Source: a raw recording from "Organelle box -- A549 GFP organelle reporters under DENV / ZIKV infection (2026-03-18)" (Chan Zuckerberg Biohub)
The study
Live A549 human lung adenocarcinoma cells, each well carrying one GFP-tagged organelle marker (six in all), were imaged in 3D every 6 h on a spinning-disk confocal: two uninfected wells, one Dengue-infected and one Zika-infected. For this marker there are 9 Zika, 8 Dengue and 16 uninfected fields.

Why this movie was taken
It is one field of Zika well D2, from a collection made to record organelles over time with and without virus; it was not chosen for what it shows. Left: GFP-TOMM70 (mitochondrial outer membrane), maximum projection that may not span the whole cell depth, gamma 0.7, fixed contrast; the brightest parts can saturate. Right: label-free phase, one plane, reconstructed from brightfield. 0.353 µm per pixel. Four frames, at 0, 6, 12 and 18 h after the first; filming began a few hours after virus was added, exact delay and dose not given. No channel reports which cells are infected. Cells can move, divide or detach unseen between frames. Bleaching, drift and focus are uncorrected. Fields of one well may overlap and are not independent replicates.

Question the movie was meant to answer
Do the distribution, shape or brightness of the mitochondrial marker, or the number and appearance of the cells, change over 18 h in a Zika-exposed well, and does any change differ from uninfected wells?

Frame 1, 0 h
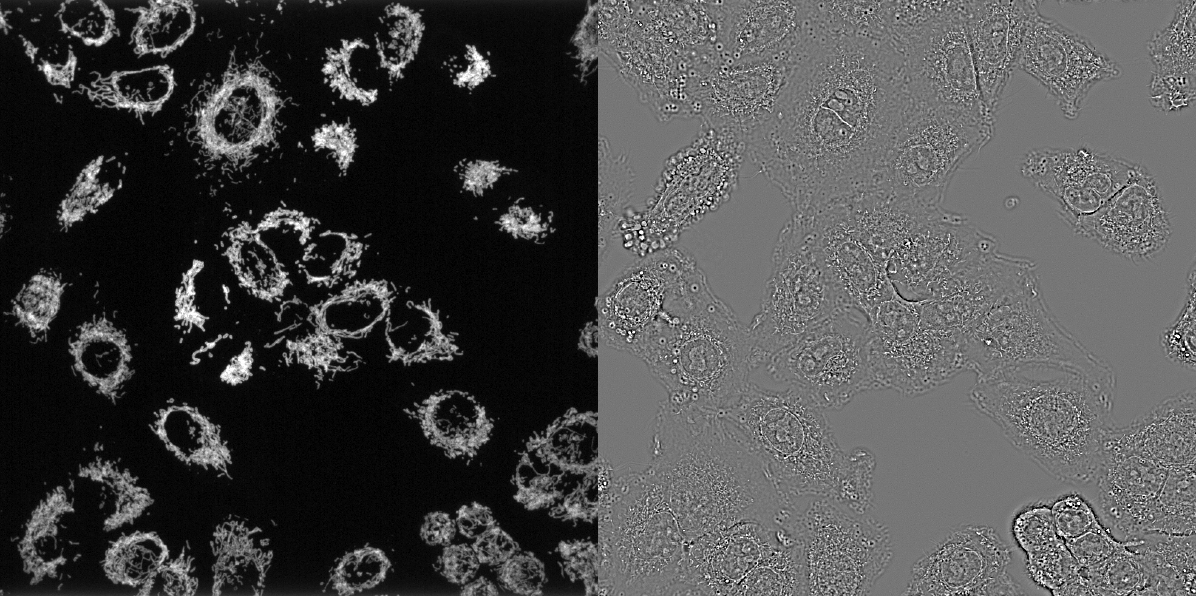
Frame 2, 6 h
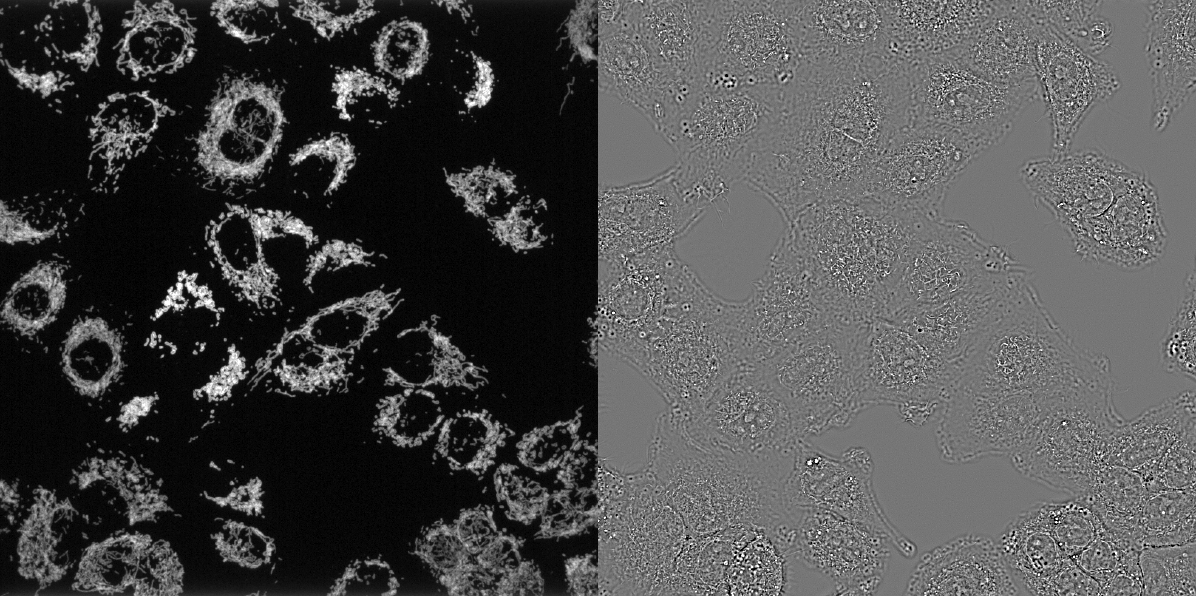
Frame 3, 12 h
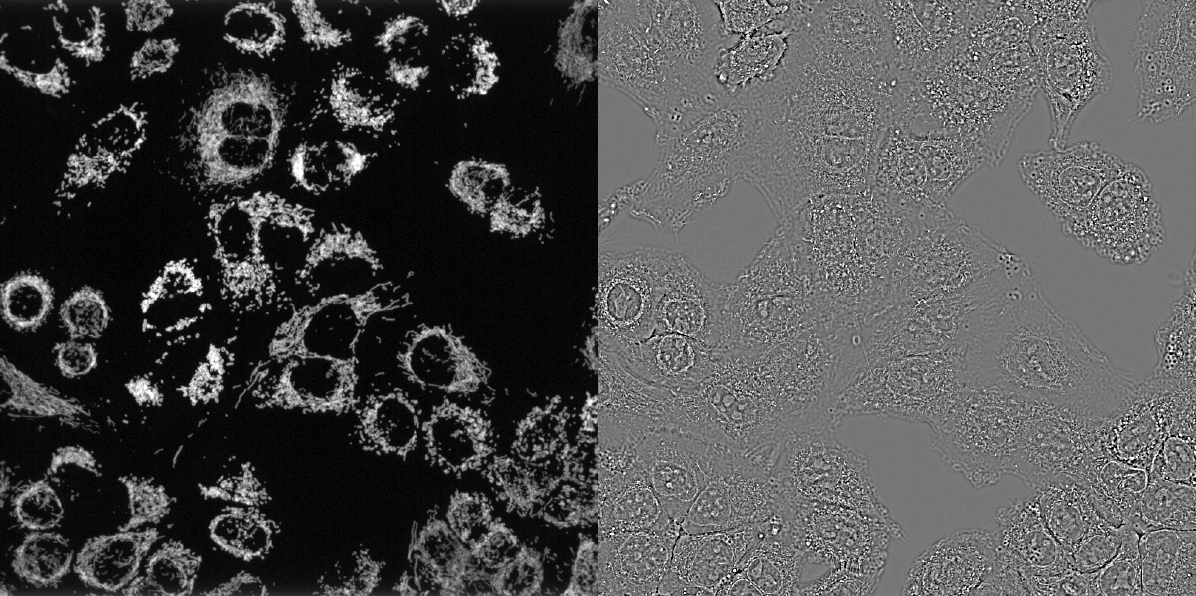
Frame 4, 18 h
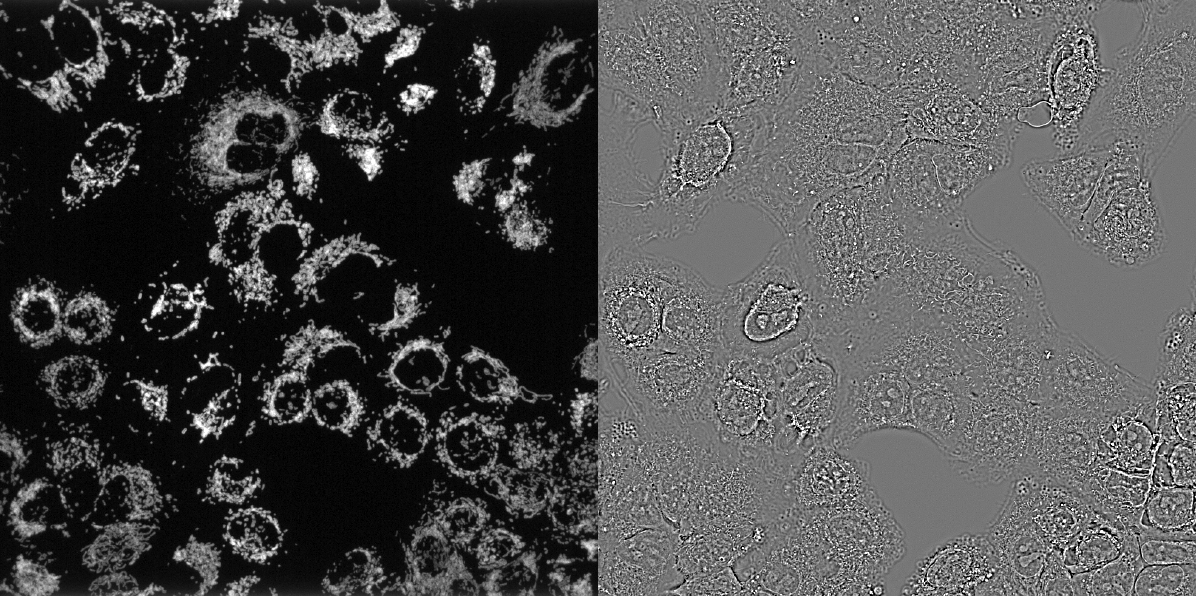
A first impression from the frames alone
Swollen or packed mitochondria give way to sparse, knotted, partly joined strands. At 6-12 h these cells hold rounded, bright pieces, several with dark centres. By 18 h they hold fewer, thinner strands joined at bright knots, with much of the surrounding area empty of marker. Progressive fission alone would leave more dots, so this looks like a second stage. Possible causes are aggregation or abnormal fusion of swollen organelles, loss of some by mitophagy, or collapse as the cell contracts. All three neighbours change within one 6 h interval, which could mean a shared cause such as local infection or a common lineage. A count of short fragments alone would miss this stage. Cell identity across the gaps is inferred.

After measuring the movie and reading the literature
Mitochondria thin as three Zika-exposed cells contract
In one Zika-exposed field, three of three neighbouring cells went from plump, bead-like mitochondria to thinner strands in the same 6 h in which the region around their nuclei became sharply outlined, which suggests cell injury; whether the virus or the contraction caused it is untested.

Three neighbouring cells beside the left-hand gap do change between 12 and 18 h. Their mitochondria are thick, bright and bead-like at 6 and 12 h, and thinner strands with bright nodes at 18 h. Skeleton width falls in 3 of 3 cells (4.39 to 3.79, 4.90 to 3.87, 6.88 to 3.69 pixels) at all four thresholds; one adjacent cell does not thin and the field as a whole does not change. Focus is an unlikely cause. In one of the three, thinning had already begun by 6 h.

Two parts of the wording are not supported. The pieces are not fewer: 17 to 16, 4 to 17 and 4 to 9. Nor is there evidence of joining: the largest piece's share falls in every cell, and branching does not rise consistently. Loss of marker is uncertain: GFP falls 29%, 19% and 4%, but 23% in the neighbour's crop, and bright pixels saturate.

The first reader missed the phase panel. In the same six hours the upper cell gains a closed, high-contrast rim around its nucleus and inner cytoplasm, with a thin skirt outside, and the lower two gain partial rims and round clear compartments. This points to injury of the whole cell, with condensation and vacuolation rearranging mitochondria that were already beaded. Cause, order and infection are untested. The maximum projection could itself contribute: if packed pieces spread out, or leave the projected depth, width falls without any organelle thinning.

The counts limit the claim. Rims or clear compartments appear at 18 h in 3 of 3 Zika fields and, by unblinded eye, 0 of 2 uninfected fields; the one Dengue field has a vacuolated cell. The mitochondrial ending is clear in only 3 of 9 rimmed Zika cells viewed, and in 0 of 5 other movies: a ZIKV_6 pair keeps round blobs and a ZIKV_4 cell keeps short tubules. An automated rim detector missed the rim I can see and was no guide. An uninfected cell carries a sparse, joined network at all times. All Zika fields come from one well.

The dataset has no paper. The nearest paper opened, PMC7785723, reports short rods and swollen puncta in Zika-infected neural cells; PMC10539660 and PMC7381349 are similar, and PMC7508361 reports vacuolating, paraptosis-like death. Monel 2017, the key vacuolation paper, could not be opened. What is left as new is the passage from beads to thin strands in three cells. The most useful test is phase and z-stacks at minute intervals, then viral-antigen staining, asking whether rim formation precedes thinning.

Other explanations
1. Projection/overlap: packed mitochondria spread out, or fold out of the projected depth. This could have produced the result: the projection may not span the cell and contracting cells change height. For: L keeps its area and GFP while width drops. Against: pieces in U and R look thinner at every threshold. About 25% as main cause; contributes to all.
2. Abnormal fusion or aggregation. For: bright nodes and a few continuous strands; L's branching rises at one threshold. Against: pieces not fewer, largest-piece share falls in 3 of 3. About 7%.
3. Mitophagy or net loss. For: GFP -29% and -19% in U and R. Against: L -4%, neighbour crop -23%, saturation, no reporter. About 9%.
4. Recovery from swelling, or ordinary heterogeneity. For: one uninfected1_5 cell has a sparse thick joined network at all times; width ratios below 0.86 occur in every movie. Against: coupled phase change in 3 of 3. About 9%.
5. Focus or display artefact. Against: sharpness 0.12-0.13 at all times, field width flat, neighbour not thinned. Unlikely. Shared cause by lineage or local infection for the three neighbours: untestable here.

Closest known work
Nearest opened: PMC7785723 (passages read): Zika-infected neural stem cells and SNB-19 at 24 h have short rods and swollen puncta, and swollen, fragmented mitochondria by EM. Same: beaded/swollen stage. Differs: fixed cells, no later thin-strand state. Left as new: only the passage from beads to thin strands with a simultaneous phase change, in 3 cells.
PMC10539660 (passages read): rounded, shortened mitochondria from 4 h post infection in JEG-3, with mitophagy and lower mtDNA; cites elongation in other cells. Differs: fixed cells, no link to cell contraction.
PMC7381349 (passages read): fragmentation in Zika-infected RPE cells at 48 h, scored tubular versus fragmented; cites dengue blocking fusion in A549 and fusion in Huh-7. Differs: two-class endpoint.
PMC7508361 (passages read): Zika-infected myoblasts show vacuolation and paraptosis-like death; cites Monel et al. 2017. Same: vacuolation. Differs: cell type; no mitochondrial sequence in the passages read.
Monel et al. 2017 (PMC5470047): could not be opened; title only: massive vacuolization and paraptosis-like death.
PMC10754076 (passage read): flaviviruses gather ER into a perinuclear compartment; mitochondria not followed there.
PMC9431523 (not opened; abstract opening): Zika cytopathic kinetics in A549 by impedance.

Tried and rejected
Automated phase-rim detector: the long-rim count found none in the main field, including the rim I can see in U, so it cannot support a negative. Its pixel count at 18 h is higher in infected fields (dark pixels Zika 115, 134, 147; Dengue 196; uninfected 15 and 0), but uninfected fields reach 201 and 129 at 12 h and ZIKV_6 had 174 at 0 h, so it is not a virus signal; rounded cells and cell-cell clefts also trigger it. Phase patch count: no separation. Isolated-blob tracking: 7-15 pairs per interval, loose matching; recovered R and L but not U, so gives no clean control rate. Focus or drift: rejected. 'Fewer' and 'joined': not supported. Field-wide fragmentation: small-piece fraction rises in 3 of 3 Zika fields (ZIKV_5 0.055 to 0.102, ZIKV_6 0.056 to 0.097, ZIKV_4 0.034 to 0.084) against 0.048 to 0.060 in uninfected1_5 and 0.054 to 0.069 in Dengue; uninfected2_6 reached 0.077 at 12 h and its 18 h value was cut off, so this is a lead only.

